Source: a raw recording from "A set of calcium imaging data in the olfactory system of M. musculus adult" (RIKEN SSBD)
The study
In vivo two-photon GCaMP imaging (Olympus FV1000) of the adult mouse olfactory system, from sensory neurons and their axon terminals to mitral/tufted cells. The collection was made to compare activity during nasal airflow (natural breathing, artificial sniffing or continuous flow) and during odors at several dilutions.

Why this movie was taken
It is one odor trial of many, not chosen for what it shows. Mitral/tufted cells (dendrites in glomeruli, inferred) express GCaMP3 in a living, tracheotomized mouse. Odor: valeraldehyde 1:100 (dilution inferred from the file name); artificial sniffing, one cycle per 0.6 s (inferred). Both panels show the same 509 x 509 µm field, 1.99 µm per pixel. Left: fluorescence in gray, fixed contrast, lightly smoothed. Right: dF/F against the mean of 48-53 s (4 µm blur): black no change, red +30%, yellow +80%, white +150% or more, blue -25%, cyan -50%. 88 frames, 0.429 s apart, 3-frame running mean, covering 39.9-77.3 s of an 81 s recording. Stimulus times are not recorded; onset near 55 s is inferred from other sampled trials of the series, and the end is unknown. No motion or bleaching correction; detector offset not subtracted. Single sniffs cannot be resolved; fast flicker or banding may be aliasing.

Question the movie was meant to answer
Does mitral/tufted calcium signal change around the odor period, and if so where, when and in which direction?

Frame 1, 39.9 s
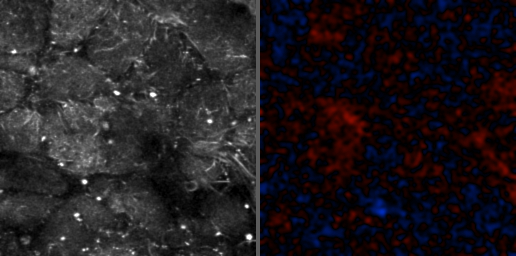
The mouse olfactory bulb is at rest here, before the inferred odor onset, with only weak, patchy differences in mitral/tufted calcium. The plane appears to cut the glomerular layer: rounded compartments roughly 100 µm across, filled with fine GCaMP3-labelled neuropil, are probably glomeruli, and the thin bright processes crossing or skirting them are probably dendrites. The darker gaps would hold unlabelled juxtaglomerular cells, glia and vessels.

From other work, sensory neurons expressing the same receptor converge on one or a few glomeruli, where they release glutamate onto mitral/tufted dendritic tufts. Spikes and synaptic input raise calcium there and brighten GCaMP3, while local inhibitory interneurons can hold that activity down. Airflow alone can also drive sensory neurons, some of which are mechanosensitive, so the artificially sniffed bulb need not be silent. Valeraldehyde will test which glomeruli are excited, suppressed or unaffected.

At this moment one brightly labelled glomerulus near the middle of the field lies modestly above its 48-53 s level, and a small spot in another lies below it. These glomerulus-scale offsets could be spontaneous or airflow-driven activity, but slow drift could produce them too; the finer mottling is mostly noise.

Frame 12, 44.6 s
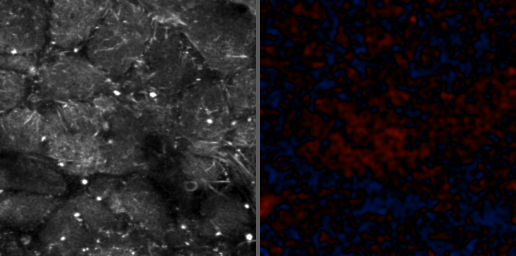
The bulb remains active at a low level without odor, with mitral/tufted calcium wavering by up to about 10% in patches about the size of a glomerulus or part of one. The bright central glomerulus rises and falls roughly every 1.5 s, with highs near 40, 42 and 43.3 s. A 0.6 s sniff cycle sampled at this frame rate would beat at about that period, so airflow probably drives this glomerulus on each sniff; in other work about half of glomeruli respond to airflow alone (PMC13116878). Small tissue movements are a weaker explanation, because the rise stops at the glomerular border.

Other changes are slower and staggered. A wedge along the central glomerulus's upper border rises on its own at 42.5-42.9 s, sharply edged, so it may be a separate small glomerulus. An upper glomerulus rises about 5% near 41 s just after the one beneath it dips, and a lower-left glomerulus brightens around 43 s, leaving a small raised patch by 44.6 s. Receptor-specific input or local circuit activity could cause these; slow drift could not. The broad, faint elevation now crossing glomerular borders remains ambiguous.

The small spot that was low, a brightly labelled tuft in a glomerulus below the centre, stays near 10% below reference until about 42.9 s, then largely recovers. Nothing here identifies inhibition.

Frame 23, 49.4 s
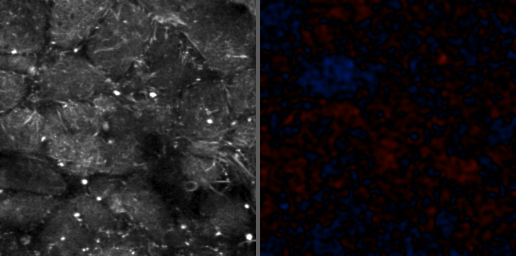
The mitral/tufted dendrites keep showing small calcium changes before the inferred odor onset, and neighbouring glomeruli do not move together. The broad elevation at 44.6 s is nearly gone by 45.5 s, as is the last raised patch in the lower-left glomerulus. By 46.3 s the bright central glomerulus rises again by about 5%, mostly within its own border, then falls and rises once more at 47.6-48.1 s, keeping the 1.5 s rhythm that a sampled sniff cycle would give. The dimmer glomerulus beside it dips by about 4% at 46.3-47.2 s without sharing that rhythm.

The glomerulus just above the bright one falls below reference by 48.5 s and further by 49.4 s, with the dip roughly matching its outline, while the wedge between them rises briefly at 48.9 s. The brightly labelled tuft below the centre also dips again near 47.2 s. This compartment-scale independence favours fluctuating receptor-specific input or local circuit activity over a uniform drift. The dips could reflect less excitation or more inhibition; calcium alone cannot tell which.

A thin process entering the bright glomerulus also brightens at 46.3-46.8 s, perhaps dendritic calcium, but the opposite-signed stripe beside it suggests slight tissue movement.

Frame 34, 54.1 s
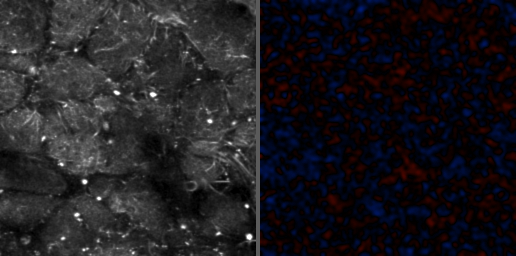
The mitral/tufted dendrites finish the pre-odor period with slow, glomerulus-specific calcium swings of about 5%, then settle close to reference just before the inferred onset. The glomerulus above the bright central one recovers from its dip by 50.2 s, rises above reference by 51.1-51.9 s and has largely faded by 53.2 s. The bright glomerulus dips at 50.2 s, while that upper neighbour is recovering, and rises at 52.4 s. The wedge between them falls at 51.9-52.4 s, sharply bordered against both, which supports a separate small glomerulus there.

These staggered, opposite swings fit independent receptor-channel input or local inhibition better than shared drift. Sniff sampling would beat at about 1.5 s, so it can explain the faster ripple of the central glomerulus but not the rise lasting nearly 2 s in the one above it. Because this interval overlaps the 48-53 s reference, a "dip" may simply be the trough of a fluctuation, not suppression. No odor response is visible by 54.1 s.

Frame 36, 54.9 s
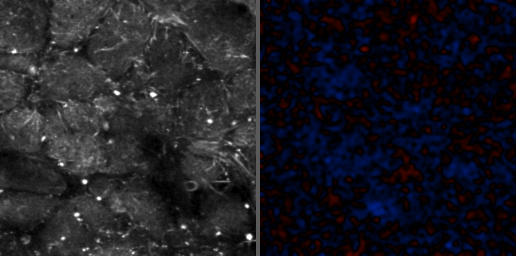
The mitral/tufted dendrites drift slightly below reference in several glomeruli at once, with no clear excitatory odor response by 54.9 s. The bright central glomerulus dips by 54.5 s, and the shallow decrease then extends into its dimmer neighbour. A large glomerulus above and to the left also dips, while the brightly labelled tuft in a glomerulus below the centre, already slightly low at 54.1 s, falls further.

These weak decreases probably reflect reduced excitatory drive or local inhibition. They are similar in size to the earlier swings, however, and span more than one glomerulus, so a shared sniff-related change or slight focal shift could also explain them. With onset only inferred to be near 55 s, I would not call this odor suppression yet.

The elevation that persists throughout lies mostly in a dark gap between glomeruli, where faint baseline fluorescence makes small changes look large; it is weak evidence for dendritic activity.

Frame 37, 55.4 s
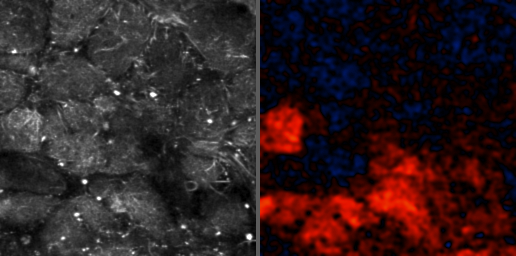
The mitral/tufted dendrites now show a strong excitatory response in a subset of glomeruli, the first change clearly larger than the pre-odor swings and consistent with valeraldehyde arriving. Calcium averages about 20-25% above reference within a glomerulus at the left edge, in lower-left glomeruli and in the one below the centre, whose tuft had just been dipping. Each frame averages three scans, so the jump in the newest scan is probably nearer 50-70%. The reversal means the earlier dip did not begin a sustained suppression.

Sensory neurons tuned to the odor probably release glutamate onto these tufts, driving synaptic calcium entry and spikes. The left-edge response stops sharply at its glomerular border, while the large right-edge glomerulus, crossed by the same scan lines, is still at reference. That difference cannot come from scan timing: the left-edge channel responds first. In other work, receptor input to different glomeruli also starts at latencies spread over about a quarter of a second (PMC8578712). Glomeruli higher in the field are quiet too, but they may have been scanned before the odor acted.

The bright central glomerulus stays slightly low; its dip predates the response, so it is not evidence of lateral inhibition. Diffuse elevation in the dark gap may be out-of-focus neuropil signal exaggerated by low baseline.

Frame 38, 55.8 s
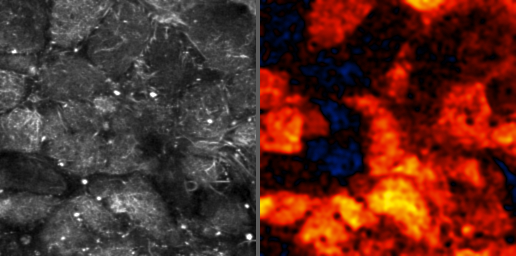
The valeraldehyde response, if the inferred onset is right, now recruits many more glomeruli and intensifies where it began. The glomerulus below the centre climbs to about 65% above reference, while an upper glomerulus, the one above the left-edge responder and the large one near the right edge go from near reference to roughly 20-30%. The dimmer neighbour of the bright central glomerulus reaches about 35%, and even a small compartment at the central glomerulus's upper-left corner rises to almost 20%. This probably reflects further receptor-driven glutamate input, with GCaMP3's slow kinetics and the frame averaging smoothing successive sniffs into a ramp.

The bright central glomerulus stays slightly low beside active ones. That fits weak tuning or local inhibition, but its decrease remains within pre-odor swings.

Part of the recruitment order is biological. The left-edge glomerulus led the right-edge one although the same scan lines cross both, so their channels start up to about one scan, 0.4 s, apart; receptor sensitivity to valeraldehyde could set such a delay. For glomeruli higher in the field, scanning before the odor acted remains an alternative.

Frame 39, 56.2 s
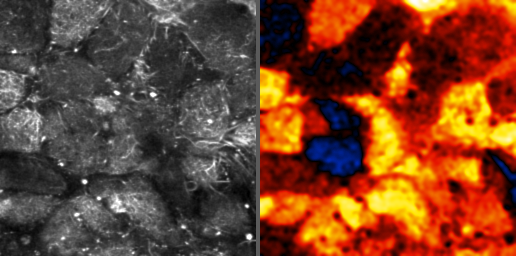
The valeraldehyde response is still spreading, but glomeruli now follow different time courses. The large right-edge glomerulus climbs from about 27% to 67% above reference, and the one above the left-edge responder overtakes it, at about 70% against 57%. Dendrites bundled between two weakly active upper glomeruli also brighten. Meanwhile the main part of the glomerulus below the centre gains more slowly, from about 65% to 78%, so its calcium may be nearing a plateau as others catch up. Its brightly labelled tuft behaves differently, still climbing from about 57% to 92%, so it may belong to another cell group or a small separate compartment. Receptor tuning and onset latency could both contribute.

The bright central glomerulus falls further, to about 9% below reference, with the decrease now more uniform and sharply bordered; the wedge above it is barely changed. Out-of-focus light from the excited neighbour should raise this signal, so suppression is now more plausible. Periglomerular or short-axon cell inhibition, or reduced sensory input, could cause it.

Several intensely bright puncta stay nearly flat inside or beside responding glomeruli; they are probably autofluorescent or calcium-insensitive, and their steadiness argues against a general brightness change.

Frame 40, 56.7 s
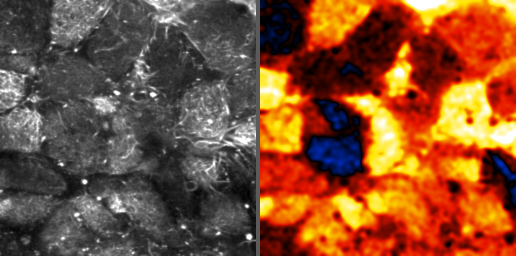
The odor response now splits in time: later-recruited glomeruli keep gaining calcium while the one below the centre passes its first peak. The large right-edge glomerulus climbs from about 67% to just over 100% above reference, as does the dimmer neighbour of the suppressed central glomerulus, from about 73%, and the upper-right glomerulus rises from about 20% to 35%. The dendritic bundle between the weakly active upper glomeruli also brightens to about 85%, so its parent cells probably receive input in a tuft outside this plane.

By contrast, most of the glomerulus below the centre falls from about 78% to 58%, while its brightly labelled tuft only levels off near 90%. Falling signal cannot come from scan timing, so this supports real differences in dynamics: receptor adaptation, or feedback inhibition onto sensory terminals or tufts. In other work much of this diversity is already present in the glutamate input to the tufts (PMC8578712).

The central glomerulus stays about 9% low without deepening while its neighbour strengthens. Sustained suppression is becoming more likely, but inhibition does not visibly scale with that neighbour's activity.

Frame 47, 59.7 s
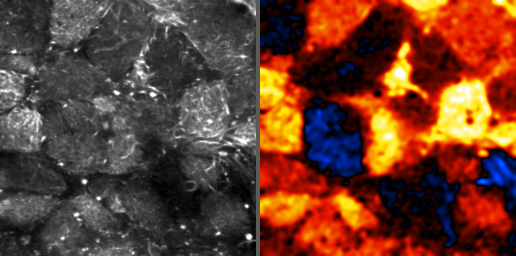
The odor response now separates into sustained, transient and suppressed mitral/tufted populations. The large right-edge glomerulus peaks near 57.5 s at about 125% and stays around 105% above reference, and the suppressed central glomerulus's neighbour and the left-edge pair also remain strongly active. Meanwhile the glomerulus below the centre collapses from about 58% to near reference by 58.8 s, its bright tuft lagging at about 30%, and the small one beneath the right-edge responder fades more gradually. Because others persist, odor ending cannot easily explain this collapse. Receptor adaptation, presynaptic inhibition of sensory terminals or delayed inhibition of the tufts could; near-baseline calcium implies that excitation has largely stopped.

Suppression also builds late. A small compartment at the central glomerulus's upper-left corner swings from about 20% above reference to 11% below it, joining the central glomerulus, which holds about 12% low, while most of the wedge sits close to reference. A dendritic bundle at the right edge drops by 15-20%. Its parent cells probably lost tonic firing, through inhibition or reduced drive. These decreases outlast the pre-odor swings while tissue shifts by less than a micrometre, so odor-evoked suppression is the better reading. In other work similar tuft suppression survived block of presynaptic GABA-B inhibition (PMC8578712), which points toward inhibition of the cells themselves; its source here remains unidentified.

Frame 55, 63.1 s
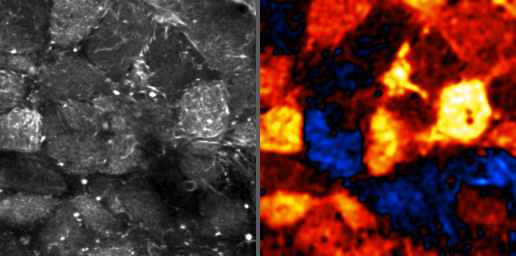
The valeraldehyde response is narrowing: a few glomeruli stay excited while others adapt and several cross into suppression. The large right-edge glomerulus holds just above 100%, so odor input probably continues. By contrast, the upper member of the left-edge pair falls from about 75% to 30% while its lower partner stays near 65-70%, and the lower-right glomerulus loses about half its elevation.

The small glomerulus beneath the right-edge responder reaches reference near 61.4 s and falls slightly below it by 62.7-63.1 s. The one below the centre, excited earlier, sinks gradually to about 8% below reference, with its bright tuft following. Simple adaptation of the odor response should stop at baseline, so this undershoot suggests lost tonic drive or slow inhibition. It also crosses the dark gap, where out-of-focus neuropil may contribute; bleaching alone fits poorly with the steady responder.

Suppression is also sharply confined: the central glomerulus and the compartment at its upper-left corner stay 12-14% low, while the wedge between them and the upper glomeruli sits at or just above reference. Inhibition spreading evenly through this neighbourhood would not leave such a gap, so the suppressed and spared tufts probably receive different input.

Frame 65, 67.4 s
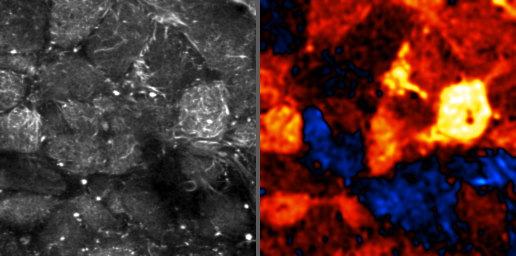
The valeraldehyde response keeps adapting unevenly while some compartments quietly gain calcium. The suppressed central glomerulus's neighbour fades gradually from about 63% to 50%, then to 42% at 67.4 s; the lower left-edge responder and the lower-left glomeruli change little until about 66.6 s, then also step down. This shared late drop probably reflects weakening odor drive, though a sniff-locked ripple could add to it. The large right-edge glomerulus still holds near 110%, so odor offset is not established, although strongly activated GCaMP3 can decay slowly.

The wedge climbs from close to reference to about 10% above it by 65.3-66.1 s, before the late drop elsewhere, and the weak upper glomerulus beside the dendritic bundle rises from about 13% to 25%. Both gains run against the fading responders, so weakening local inhibition or growing input could explain them. The central glomerulus stays low, only easing from about 12% to 7% below, and the compartment at its upper-left corner does not ease.

The glomerulus below the centre and the right-edge dendritic bundle also remain low, making their undershoot a state lasting seconds, probably sustained inhibition or lost tonic drive.

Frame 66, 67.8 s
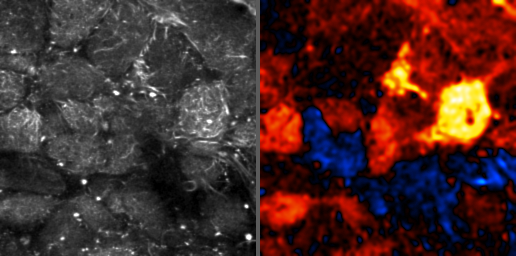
The excited mitral/tufted dendrites now lose calcium together, so weakening odor drive, perhaps valeraldehyde offset, becomes more likely. The lower left-edge responder falls from about 47% to 33% and the central glomerulus's neighbour from about 42% to 27%, continuing the step seen at 67.4 s. Several upper glomeruli sink toward reference, and even the large right-edge glomerulus eases from about 109% to 92%. Less glutamate from sensory terminals would do this, with GCaMP3 decay slowing the fall.

The wedge moves the other way, climbing from about 10% to 17%, so it does not simply share this loss of drive. Release from inhibition could explain it. The glomerulus below the centre also returns from about 10% below reference to near reference, perhaps an early recovery.

The central glomerulus instead stays suppressed and deepens slightly, reversing the easing on its right. Some of that may be less out-of-focus light from its fading neighbour.

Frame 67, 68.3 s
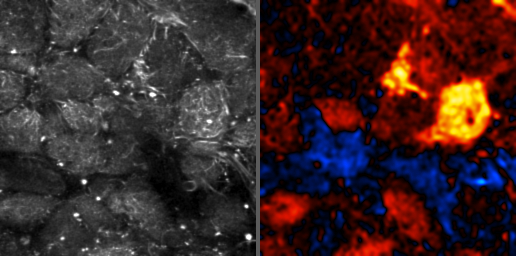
The odor-excited mitral/tufted tufts shut down quickly while other glomeruli rebound, which makes valeraldehyde offset the likeliest reading. The lower left-edge responder and the central glomerulus's neighbour fall from about 30% to 5-10% in one frame, much faster than their slow adaptation. Loss of sensory glutamate, perhaps with inhibition, would do this. The large right-edge glomerulus now joins them, dropping from about 92% to 69%, although it keeps most of its signal, while the upper dendritic bundle barely changes, at about 60%; their cells may keep firing, or their calcium may clear more slowly.

The glomerulus below the centre jumps from near reference to roughly 20%, and its neuropil visibly brightens, although its bright tuft does not follow. The wedge stays raised near 18%. Release from inhibition, post-inhibitory rebound or an odor-off input could explain the jump; some neurons around glomeruli are known to respond specifically to odor offset (PMC3578271).

The central glomerulus stays suppressed, so recovery is not general. The dim compartment below the left-edge responder slips below reference, perhaps partly because it loses out-of-focus light from that neighbour.

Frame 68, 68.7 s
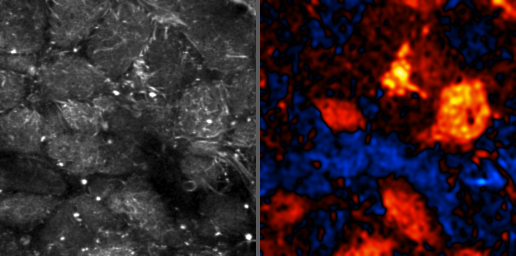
Mitral/tufted excitation keeps collapsing while a few rebounding glomeruli gain calcium, strengthening the case for valeraldehyde offset. The large right-edge glomerulus, the steadiest responder, falls again, from about 69% to 47%, and the dendritic bundle eases slightly. Their input has probably weakened too, with slow clearance from strongly loaded dendrites and GCaMP3 decay explaining why they lag.

The suppressed central glomerulus's neighbour drops to near reference in its upper part and clearly below it in its lower part, while the lower left-edge responder stops at reference. Lost sensory drive alone should return tufts to baseline, as at the left edge, so the neighbour's early undershoot suggests lingering inhibition or reduced tonic input.

The wedge and the glomerulus below the centre instead climb to roughly 25-30%, with sharp borders against the still-suppressed tissue. Only the second was depressed during the odor, so rebound is plausible there, whereas the wedge had been gaining already and may be released from inhibition. The central glomerulus shows that suppression need not end in a rebound.

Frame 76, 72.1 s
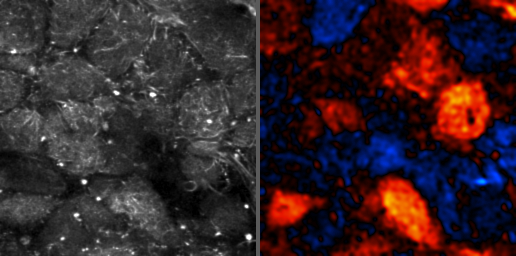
The mitral/tufted dendrites have entered a structured after-response: some glomeruli gain calcium for seconds while the original excitation fades. The glomerulus below the centre climbs from about 29% to 50% by 70.0 s and stays there, its bright tuft following weakly and later, and a lower-left glomerulus rises from about 15% to 27%. GCaMP3 decay cannot create these increases, and they last too long for aliased sniffing. Rebound or disinhibition could drive them. Alternatively, in the glomerulus below the centre, which fired early and then collapsed, falling odor concentration may let overdriven sensory neurons resume.

The wedge's gain is briefer: it levels off near 28%, then falls to about 15%. The upper dendritic bundle fades to roughly 20% as the weak glomerulus beside it brightens to a similar level. The large right-edge glomerulus slows its fall, from 47% to about 37%, too persistent to be indicator decay alone.

The bright central glomerulus recovers only to about 4% below reference, while the compartment at its upper-left corner passes from suppression to slightly above reference. Its formerly excited neighbour stays nearly 10% low. Two upper glomeruli also sink below reference within clear borders, so post-odor suppression now includes channels that the odor had excited, by inhibition or reduced drive.

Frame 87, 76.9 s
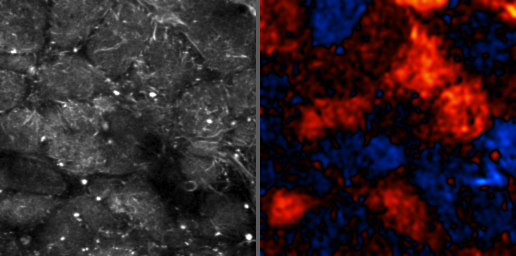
The post-odor activity is now winding down, but at a different pace in each group of mitral/tufted dendrites. The glomerulus below the centre holds near 50% until about 73 s, eases to roughly 30% by 76.0 s, then halves to about 15% within a second. This quickening fall suggests its drive ends, or inhibition returns, rather than GCaMP3 simply decaying. The large right-edge glomerulus declines more steadily, from about 37% to 23%, as its lingering firing or calcium load subsides.

The weak upper glomerulus beside the dendritic bundle instead gains, from about 23% to just over 30%, and the compartment at the central glomerulus's upper-left corner, suppressed during the odor, rises to almost 20%, matching the wedge beside it. Such late activity, many seconds after the likely offset, probably reflects persistent or rebound firing, or residual odor. Fading and gains in one frame argue against bleaching or focal drift.

The formerly excited central neighbour, the excited upper glomerulus and the right-edge bundle remain low, and the central glomerulus still wavers slightly below reference, so baseline is not restored.

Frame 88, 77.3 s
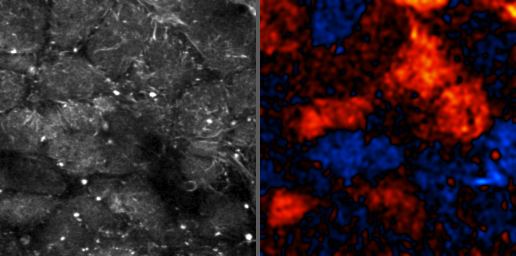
The bulb ends the movie still out of its pre-odor state, with neighbouring mitral/tufted compartments moving in opposite directions. The bright central glomerulus sinks more uniformly below reference, to about 9%, while along its upper border the corner compartment strengthens to nearly 30% and the wedge to about 20%. The sharp boundary between them argues against bleaching or a shared brightness change and fits separate receptor input or local inhibition. The central dip is within the size of its pre-odor, probably sniff-locked swings, but the elevation along the border is well above any pre-odor swing there, so it is more likely a late after-effect of the odor.

The glomerulus below the centre keeps fading, to about 10%, so its delayed activity is nearly over. The large right-edge glomerulus and the weak upper one beside it barely change, and the central neighbour, the upper glomerulus and the right-edge bundle stay low.

Over the movie, calcium therefore changed in both directions: selective excitation from about 55 s, suppression in other glomeruli, then staggered rebound and undershoot after the likely offset. The circuit sources remain unidentified.

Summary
Each glomerulus gathers sensory axons carrying one receptor type, which excite mitral/tufted tufts, while local interneurons can restrain both; this wiring is known from other work. From 39.9 to 54.9 s, the GCaMP3-labelled dendrites showed only weak, glomerulus-sized calcium swings of about 10% or less. In the bright central glomerulus they recurred about every 1.5 s, as sampled sniffs would, so airflow probably drives it.

Around 55.4 s many glomeruli were excited, some by 80-100% or more within about two seconds, the left-edge glomerulus ahead of the right-edge one. Their courses then diverged. The large right-edge glomerulus stayed above 100% until about 67 s, while the one below the centre peaked near 56 s and collapsed by 58.8 s. The bright central glomerulus and a dendritic bundle at the right edge fell 10-20% below reference.

At 67.4-68.7 s most excitation fell abruptly, probably at odor offset. The glomerulus below the centre then rose to about 50% by 70.0 s, the wedge above the central glomerulus rose more briefly, and some formerly excited tufts undershot. At 77.3 s the bulb had still not returned to its pre-odor state.

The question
Yes: mitral/tufted calcium changes around the inferred odor period, in both directions. The frame at 54.9 s is near reference. By 59.7 s excitation fills glomeruli at the left and right edges, the central glomerulus's neighbour and the upper dendritic bundle, while the central glomerulus and right-edge bundle are reduced. The frames at 68.3 and 77.3 s show later decay, rebound and undershoot.

The movie answers where and in which direction clearly, but when only partly, because stimulus times are unknown and averaging blurs onset. Two further valeraldehyde trials of the same field show excitation at the same frame, the same central suppression and the same fall near 68 s, so the pattern is locked to the trial. Without a blank trial, airflow or valve effects are not excluded. Amplitudes understate the true fractional change because the detector offset was not subtracted, and weak decreases overlap baseline swings.

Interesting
1. The central glomerulus, whose pre-odor rhythm suggests airflow-driven firing, is the one valeraldehyde suppresses, beside a strongly excited neighbour and a spared wedge (59.7, 68.3 s). The odor may remove sniff-driven tonic activity through selective inhibition or reduced receptor input rather than uniform surround inhibition. I am fairly confident of the pattern, which recurs in the other trials for the central glomerulus, not of the cause; in one of them the wedge was excited early. Faster imaging of sensory terminals in the same glomeruli, then silencing periglomerular or short-axon cells, would separate these.

2. The glomerulus below the centre fires early, collapses, then reactivates near the likely offset. All three trials repeat this, with a smaller reactivation of about 25-35% in the other two. Overdriven sensory neurons, feedback inhibition or rebound could explain it. I am confident of the sequence and unsure of the mechanism. A dilution series with recorded odor timing, plus terminal imaging, would test it: overdrive should disappear at low concentration.

3. The weak upper glomerulus beside the dendritic bundle gains calcium late and remains raised at 77.3 s, as do the compartment at the central glomerulus's upper-left corner, which was suppressed during the odor, and the large right-edge one. Persistent or rebound firing or residual odor is possible; I have low confidence in any of these. Longer recordings with a photoionization detector, blank trials and electrophysiology could distinguish them.

